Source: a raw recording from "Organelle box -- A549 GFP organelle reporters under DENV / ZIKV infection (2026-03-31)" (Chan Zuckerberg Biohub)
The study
Live A549 human lung adenocarcinoma cells, each well carrying one GFP-tagged organelle marker (SEC61B, TOMM20, EEA1, PEX3, CLTA or RAB11A), were imaged in 3D every 6 hours in two uninfected wells, with dengue virus or with Zika virus. With PEX3, this collection lists only uninfected (wells A4, B4) and dengue (well C4) fields.

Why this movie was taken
It is one uninfected control field, from well A4, in a systematic collection; it was not chosen for any event. Left: GFP-tagged PEX3, a peroxisome marker, as a maximum projection that may not span the whole cell depth. Right: label-free phase of the same field, one plane, reconstructed from brightfield. Spinning-disk confocal, 0.352 µm per pixel. There are only 4 frames, at 0, 6, 12 and 18 h after the first; filming began a few hours after virus was added to the infected wells. Cells can move, divide or detach unseen between frames. GFP is shown at gamma 0.7 with fixed contrast, and the brightest parts can saturate. Bleaching, drift and focus are uncorrected. Predicted nucleus and membrane channels are not shown.

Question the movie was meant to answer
Without virus, how are the PEX3 signal and the cells' number, shape and arrangement at each time point, and does anything change over 18 h?

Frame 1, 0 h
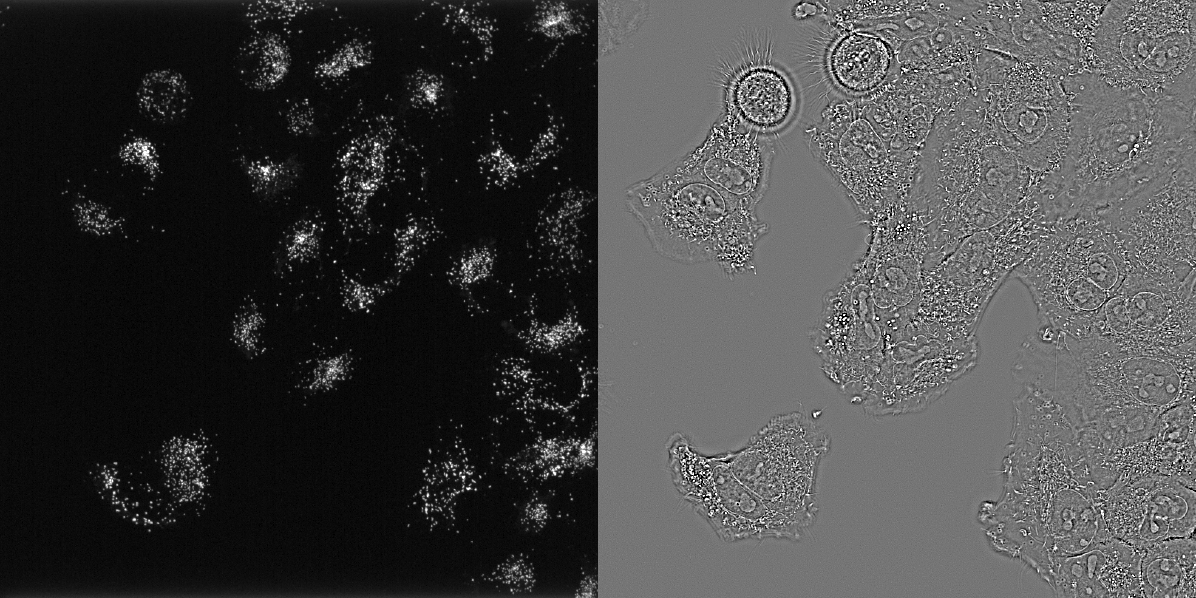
These A549 cells grow as an adherent epithelial sheet, and GFP-PEX3 marks the membranes of their peroxisomes. PEX3 sits in that membrane and docks PEX19, the carrier that delivers other peroxisomal membrane proteins. Peroxisomes oxidise very-long-chain fatty acids, handle hydrogen peroxide and help make ether lipids; they also host MAVS antiviral signalling. In other work, flavivirus capsid bound PEX19 and infected cells lost peroxisomes (PMC6678468), although Zika capsid could cause that loss without binding PEX19 (PMC8874546), so this uninfected field shows how much the organelles vary without virus.

At 0 h the cells look healthy. Most are flat and spread, with clear nuclei and nucleoli, joined in a large sheet with a free margin; smaller groups sit on open substrate, where they have room to spread or migrate. Their peroxisomes are many separate puncta with little diffuse signal between them, as expected if PEX3 is mostly in membranes. In many cells the puncta crowd beside the nucleus, probably around the microtubule-organising centre, while in others they spread widely or curve around a dark nuclear area. Two cells, each about 20 µm across, have rounded up, still tethered by fine retraction fibres. In the one against the sheet, clumped material like condensed chromosomes lies in the middle and the peroxisomes crowd to one side, so it is probably in mitosis. In the other, puncta are sparse and scattered and no chromosome figure is clear; mitosis is likely, but one frame cannot exclude detachment.

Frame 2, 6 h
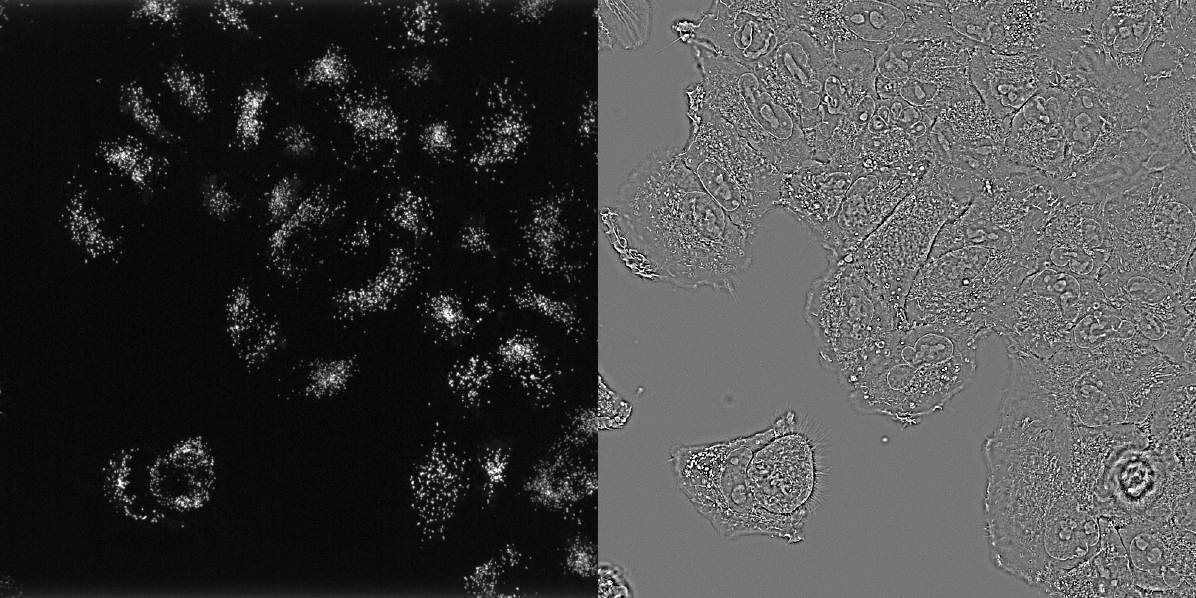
The sheet has become more continuous over these 6 h, probably through both migration and division. The small group that stood apart now abuts the main sheet, closing the gap between them, and cell cover rises from about 64 to 73% of the field. Both rounded cells are gone, and flat cells with separate peroxisome clusters occupy that area, two of them side by side with parallel elongated nuclei. This fits mitotic exit, with daughters respreading and sharing the peroxisomes, and makes detachment less likely, though the divisions went unseen and incoming cells could also contribute.

In the isolated pair, one cell has rounded and drawn in, leaving fine fibres on its free side. It shows no clear nuclear outline, only clumped strands like condensed chromosomes in the middle, so it is probably in early mitosis. Its peroxisomes, spread through the cell at 0 h, now gather mainly in two masses on opposite sides of the strands, with a thinner rim between. In HEK293 and HeLa cells peroxisomes cluster at the spindle poles during division (PMC2633614); the same may be happening here, but the spindle is unlabelled. A small, rough, rounded body in the sheet could be a dividing or a dying cell.

PEX3 stays punctate, with no field-wide loss. Clusters have moved and changed shape as cells rearranged, and neighbouring cells still differ in brightness, so single-cell differences need no virus.

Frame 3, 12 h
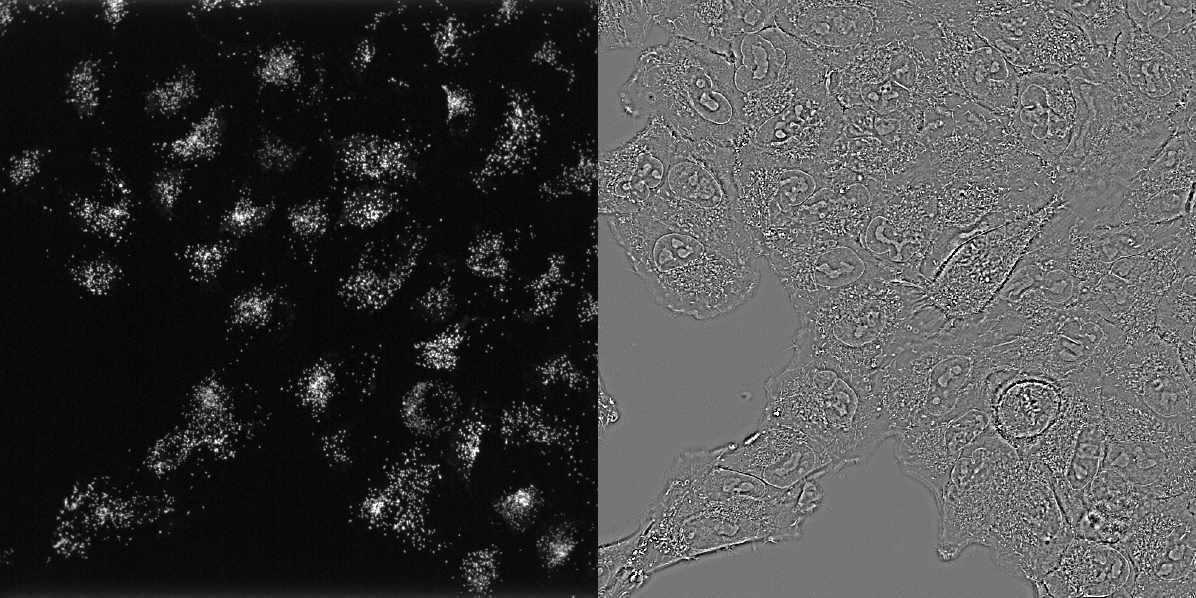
The sheet keeps closing its open space, covering about 85% of the field, and the formerly isolated pair is now part of a bridge of cells joined to the main margin. Cells also fill the open strip beside the group that joined earlier. Migration, spreading and division probably all contribute.

The rounded cell of that pair is no longer recognisable. Flattened cells with several nuclei and separate peroxisome clusters fill the bridge, which fits completed mitosis and respreading of daughters. Sheet cells moving in could look the same.

Within the sheet, another cell has rounded up. A compact bar of clumped material lies at its centre, resembling a metaphase plate seen from the side, so it is very probably in mitosis. PEX3 puncta lie around this darker interior, much denser on one side of the bar than the other; the chromosome and spindle region probably excludes them. Nearby, a spindle-shaped cell has thick raised edges and fibres at one end, so it has probably contracted, without the rounding of mitosis. The small, rough rounded body is no longer at its earlier place; a granular body nearby may be its remains, leaving its fate unresolved.

PEX3 remains punctate, without obvious field-wide loss. Its clusters range from compact to spread or curved around nuclei, and dim cells persist beside bright ones, so uninfected cells redistribute peroxisomes while keeping them.

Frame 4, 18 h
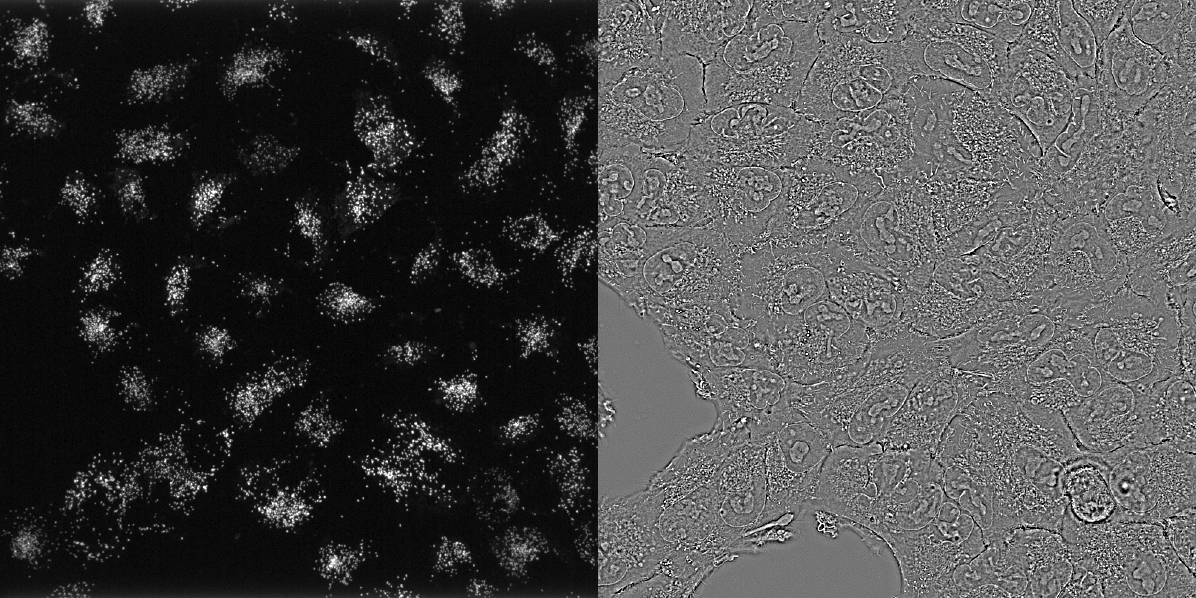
The sheet is now almost confluent: only two small openings remain, and the bridge has broadened into continuous epithelium. Flat cells and separate peroxisome clusters are more numerous than at 12 h. Division probably supplies some of these cells, while migration and spreading carry them into the open space.

The rounded cell whose peroxisomes ringed a dark interior is gone, and flattened cells occupy its place, consistent with mitotic exit, though its daughters cannot be identified. Another rounded cell has appeared in the sheet near the earlier granular body. Its contents are rough and its PEX3 signal dim and partly hazy, so it could be mitotic or dying.

Many cells in the crowded interior hold compact peroxisome clusters, while those in the bridge spread theirs widely, perhaps following cell shape and microtubule layout. Over 18 h, this uninfected field gains cells and rearranges its peroxisomes but keeps PEX3 punctate without field-wide loss. Dim cells persist throughout, so a dim cell alone would not indicate infection.

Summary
These A549 cells form an adherent epithelial sheet that closes its open space while each cell keeps a population of peroxisomes. PEX3 sits in the peroxisomal membrane and helps bring in other membrane proteins, so its puncta report organelles rather than their metabolic activity. At 0 h the sheet has a broad free margin, smaller separate groups, and two rounded cells tethered by retraction fibres, one with chromosome-like clumps. By 6 h one separate group abuts the sheet and flat cells occupy the rounded cells' area, consistent with mitotic exit; one cell of the isolated pair has rounded, with chromosome-like strands between two main peroxisome masses. At 12 h cells bridge the remaining gap and another rounded cell holds a bar like a metaphase plate, its peroxisomes around it and mostly to one side. At 18 h only two openings remain, and that cell's place holds flattened cells. Division, migration and spreading probably all contribute. PEX3 clusters are repeatedly reshaped and remain punctate.

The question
The movie answers partly. Between 0 and 18 h the cells become more numerous: separate PEX3 clusters rise from roughly 30 to 55–60, although clusters are only a proxy for cells. Cell cover rises from about 64 to 73, 85 and 94% of the field. Most cells stay flat with clear nuclei; a few are rounded in individual frames, and the sheet goes from open-edged (0 h) to nearly confluent (18 h). PEX3 is punctate in all four frames, varying between cells from compact to spread and dim to bright. Total signal grows with the cell layer, while the typical brightness of a punctum does not change and puncta per 1000 µm² of cell layer stay near 61–66, so there is no field-wide loss. Small changes in peroxisome number or brightness per cell remain unresolved, because projection depth, focus and bleaching are uncontrolled. One field cannot define the normal range: a field from the other uninfected well had about 49–57 puncta per 1000 µm². Divisions went unseen.

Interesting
1. Cells with chromosome-like figures arrange their peroxisomes unevenly: to one side at 0 and 12 h, in two opposite masses at 6 h. In HEK293 and HeLa cells peroxisomes gather at the spindle poles (PMC2633614), so the two masses may mark poles; the one-sided cells could be tilted spindles cut by the projection, or could share peroxisomes unequally. Confidence is moderate for mitosis, low for the cause. Full-depth imaging every few minutes with DNA and tubulin markers would test it.

2. A dim PEX3 cell lies at nearly the same place within the sheet in all four frames, while neighbours are brighter. Its puncta are individually among the faintest each time, roughly half to two-thirds of the typical value. If it is one cell, low reporter expression may be stable; depth could also explain it, but fewer peroxisomes alone would not. Confidence is moderate. Continuous tracking, full-depth imaging and PMP70 or catalase staining would separate these.

3. At 18 h several bridge cells spread their peroxisomes widely (cluster radius about 11–12 µm, against about 7 µm elsewhere), yet some free-edge cells at 0 and 18 h keep compact clusters. Cell spreading or microtubule layout may therefore matter more than simply having a free edge. Confidence is low. Micropatterned cells of set area and microtubule disruption would test it.

